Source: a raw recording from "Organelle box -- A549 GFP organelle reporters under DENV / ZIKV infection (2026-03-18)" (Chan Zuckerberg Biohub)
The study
Live human lung adenocarcinoma A549 cells, each well carrying one GFP-tagged organelle marker, were imaged in 3D every 6 h on a spinning-disk confocal in Dengue-infected, Zika-infected and two uninfected wells. The collection records organelles and cell shape across these conditions.

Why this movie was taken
It is one of 8 Zika-well fields (well D5) with this marker; the marker was also filmed in 9 Dengue fields (C5) and 16 uninfected fields (A5, B5). It was not chosen for what it shows. Left: GFP-tagged ATP1B3, a plasma membrane marker, as the archive's maximum projection, which may not span the cells' whole depth (reduced in size, gamma 0.7, fixed contrast; the brightest parts can saturate). Right: label-free phase of the same field, one plane, reconstructed from brightfield. 0.353 µm per pixel. Four frames, at 0, 6, 12 and 18 h after the first; filming began a few hours after virus was added, dose not given. No channel reports which cells are infected. Cells can move, divide or detach unseen between frames. No correction for bleaching, drift or focus. Fields of one well may overlap and are not independent replicates.

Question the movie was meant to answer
In a Zika-exposed well, do the distribution and brightness of ATP1B3-GFP, and the shape, number and attachment of cells, change over 18 h, and if so how?

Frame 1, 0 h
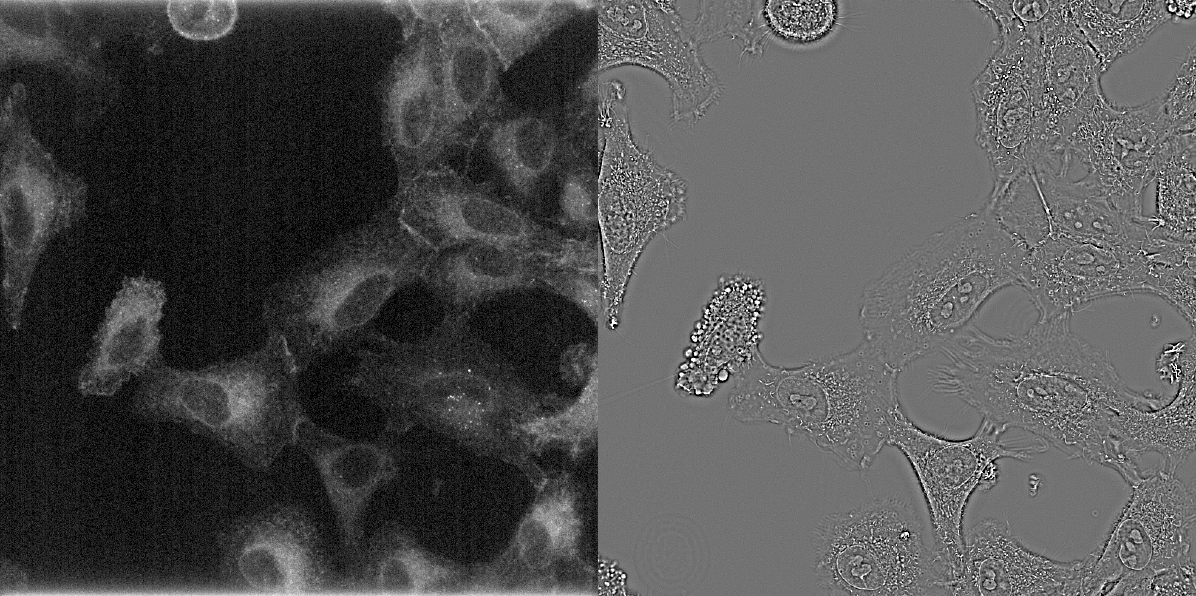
These A549 cells are lung adenocarcinoma cells carrying GFP on ATP1B3, the β3 subunit of the Na,K-ATPase. In other work, β subunits fold and pair with the catalytic α subunit in the ER, gain their sugars, and escort the pump through the Golgi to the surface, where it maintains the Na⁺ and K⁺ gradients behind cell volume and membrane potential; β subunits also contribute to cell adhesion (PMC8192048). Zika translates and replicates on ER membranes, so infection could alter this marker's synthesis, export or turnover, and eventually cell attachment.

At this first point most cells are alive-looking, flat and spread, joined in a loose, sub-confluent network with intact nuclei and nucleoli in phase. ATP1B3 lies in two pools: a diffuse perinuclear haze with a faint nuclear rim, probably protein in the ER and secretory pathway, and brighter short lines where neighbours meet, with scattered puncta that may be endosomes or other vesicles. Thin, spread membrane seen face-on gives little signal, so the surface pool is probably understated.

Two cells differ. One is round with a bright membrane outline and retraction fibres, so probably mitotic, though it could be detaching; another is narrow, granular and blebbed around an intact nucleus, which could be respreading after division, stressed or dying. Uninfected fields hold rounded and blebbed cells too, so neither can be attributed to Zika.

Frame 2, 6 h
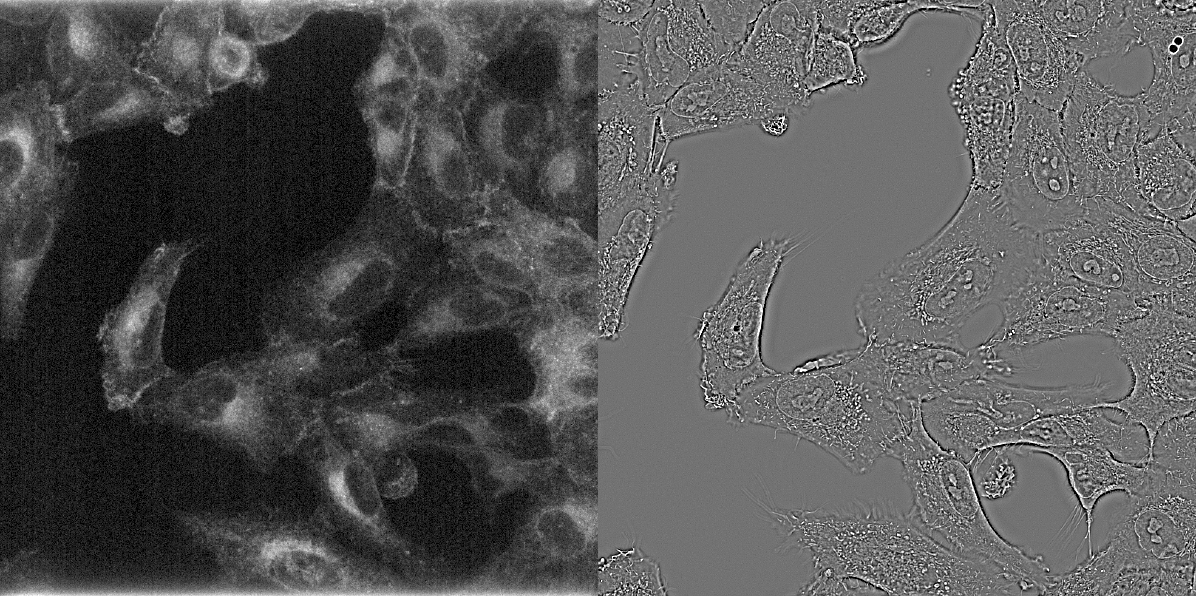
The population is spreading, migrating and making contacts, with no general loss of attachment. Bare substrate in view shrinks from about 17,000 to 12,000 µm². Cells now line the upper-left edge of the gap, where the round cell had been, and the lower cells extend broad, fringed margins. Landmark cells barely moved, so this is true occupation; migration into the field and division could both contribute, but six hours between frames hides lineages. Narrow, overlapping cells now crowd the place of the cell that held puncta.

The blebbed cell's place holds a smooth, spread cell with trailing fibres, so it probably recovered or was respreading after division, unless another cell replaced it. A small, round, granular cell or cell remnant beside the lower cells may be dying.

ATP1B3 keeps both pools. It still marks contacts and free edges, but its inner pool is already gathering to one side of the nucleus: several cells hold a denser crescent, and a few a compact, rounded mass, two of them among the vesicle-rich cells on the gap's edge. In one, the mass lies in the hollow of a bent nucleus. This is probably ER–Golgi protein. In other work Zika gathers perinuclear ER, but uninfected cells show one-sided crescents too, so ordinary Golgi position could explain much of this.

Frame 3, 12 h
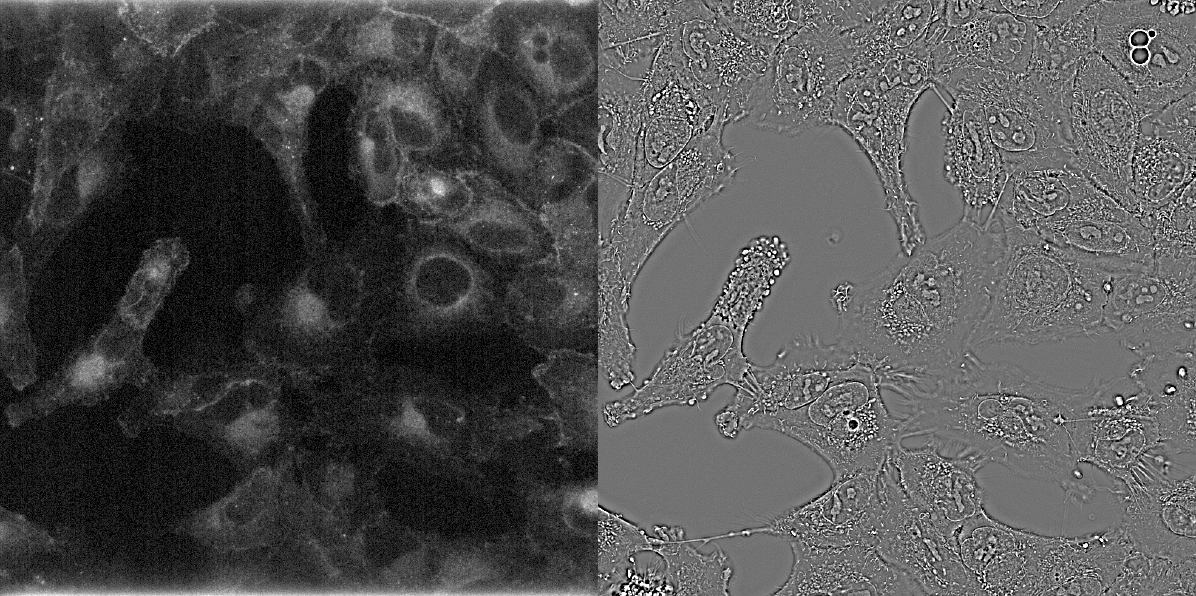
ATP1B3 is dimming across the cells while its inner pool stands out as compact, rounded masses beside the nucleus. Mean signal over the cells is about 30% below that at 6 h. Uninfected fields filmed alike fell by no more than about 10%, which argues against bleaching, though not against a focus change in this well. Contact lines also dim, but no more than the rest of the cell, so there is no clear selective loss from the surface.

In the broad cell at the gap's edge, a loose crescent at 6 h, the marker now fills a mass of roughly 80 µm². In phase that mass is a smooth, finely textured zone, with coarse granules pushed to its rim and the nucleus beside it. Elsewhere a mass sits in the fold of a bent nucleus. That looks more like a body of gathered membrane than a thick cell centre. In other work Zika concentrates ER into large perinuclear replication compartments (PMC10754076), clustered on one side of the nucleus in A549 cells (PMC13288479); this is a plausible guess, with a compacted Golgi the main alternative. One cell has instead a sharp ring around its nucleus, consistent with marker in the nuclear envelope and adjoining ER.

Most cells stay attached, and a tapered cell extends into the gap. The lone cell's place holds two joined cells, one covered in blebs or vesicles. A pair of droplets or vacuoles in one cell, about 3 µm wide at 6 h, now measures about 6 µm and excludes ATP1B3.

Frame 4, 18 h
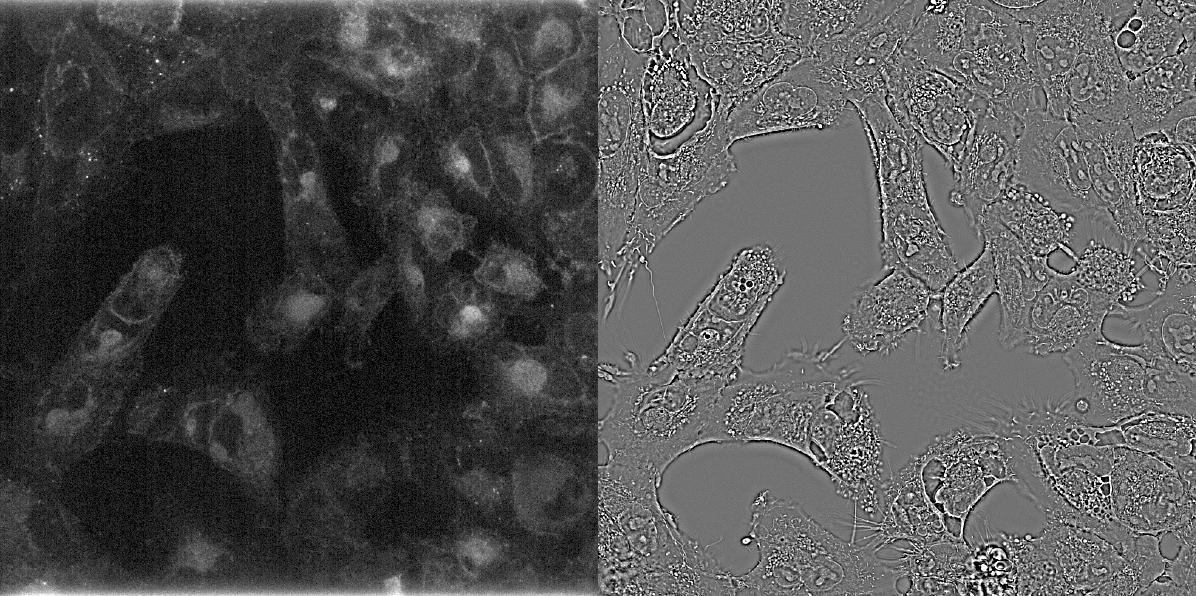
ATP1B3 stays dim across the cells, about 37% below 6 h, while many cells now carry a compact mass against the nucleus. The masses have not brightened; they stand out because the surrounding cytoplasm has faded. In phase several are smooth, round bodies that press into the nucleus, one bending it into a kidney shape. That favours a real inclusion over a thick, contracted cell centre, and resembles the one-sided Zika replication clusters described in A549 cells (PMC13288479), though a compacted Golgi is not excluded and nothing here labels virus. The sharp nuclear ring is no longer evident; the cell with the kidney-shaped nucleus lies nearby, perhaps the same one. Crisp contact lines survive between some neighbours, so marker clearly remains at the surface.

In the centre, spread cells draw in. The broad central cell, apparently the same one, has become a small granular body still holding its mass, and a gap of about 1,400 µm² replaces the thin margins around it. Smooth concave edges suggest cells pulling against remaining anchors. Elsewhere cells keep filling space, so total bare area does not grow.

Several cells, lower in the field and at its upper edge, now hold or border large clear spaces, probably vacuoles, and a refractile cluster may be a dying cell. Comparable large spaces are absent from three uninfected fields at this time. Zika can cause ER-derived vacuolation in other work (PMC6971992), so an infection effect is plausible, not proven.

The blebbed cell is smoother, though vacuolated, so its blebbing was probably not terminal. Most cells remain attached.

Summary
The Na,K-ATPase β3 subunit is made in the ER, pairs with the catalytic subunit and is normally exported to the surface, where the pump maintains ion gradients. At 0 h, ATP1B3 formed a loose perinuclear haze, probably secretory-pathway protein, plus crisp lines at some contacts, in flat, spread, sub-confluent cells. By 6 h, more cells occupied the edges of the gap, through migration or division, and ATP1B3 had gathered into crescents and a few compact masses beside the nucleus. By 12 h the cells were dimmer overall, compact masses stood out and one cell had a sharp nuclear ring. By 18 h masses were common, several pressing into a bent nucleus; some cells were compact, granular or vacuolated, and a gap had opened in the centre while cells filled space elsewhere. Contact lines persisted and most cells stayed attached. Uninfected fields kept their brightness and gained no such masses. Zika gathering ER membranes on one side of the nucleus would fit; it was not shown directly.

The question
Largely yes, as a difference between wells. Distribution: haze at 0 h, crescents and first masses at 6 h, compact masses at 12 and 18 h. An automatic count of compact spots rose from 2 to 10, 10 and 15, and was also higher after 0 h in a second, separate Zika field; in three uninfected fields it stayed level or fell (4–9 at 0 h, 3–5 at 18 h). Brightness: mean signal over the cells fell about 37% from 6 to 18 h here and 34% in the second Zika field, against +5% to −13% in uninfected fields, so bleaching is an unlikely cause. The masses did not brighten, and contact lines dimmed no more than the rest, so a selective surface loss is not shown. Shape: retracted and vacuolated cells were prominent only at 18 h; large vacuoles were absent from the uninfected fields. Number and attachment: bare area fell from about 17,000 to 6,000 µm², so the population still spread or grew; attachment was largely kept, with one refractile cluster perhaps dying. Entry, division and loss cannot be separated. With one Zika well, and no infection reporter, the link to Zika is likely but not proven for any cell.

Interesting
1. Compact ATP1B3 masses fill smooth zones in phase, rimmed by granules, and some dent the nucleus; neighbours may lack them. This could reflect asynchronous infection, since Zika replication membranes cluster on one side of the nucleus in A549 cells (PMC13288479), or a compacted Golgi. I am sure of the masses and fairly sure they are true inclusions, but not of their identity. Staining for dsRNA, Zika envelope protein, ER and Golgi, with Endo H digestion of ATP1B3, would test where it is held.

2. Blebbing seems reversible at one site: blebbed at 0 h, smooth at 6 h, one of two joined cells blebbed at 12 h, smoother at 18 h. This could be recovery from stress, respreading after division, or replacement by another cell. Blebbed cells also occur in uninfected fields, so it need not involve Zika. Confidence is low; imaging every few minutes with a caspase reporter would decide.

3. A pair of round bodies in one cell widens from about 3 µm at 6 h to 6 µm at 12 h and matches holes in the ATP1B3 signal. They could be lipid droplets or vacuoles lacking this marker, and differ from the large clear spaces of 18 h: similar droplets sit in an uninfected field from 0 h. I am fairly sure of the exclusion; lipid and endolysosomal dyes would identify them.

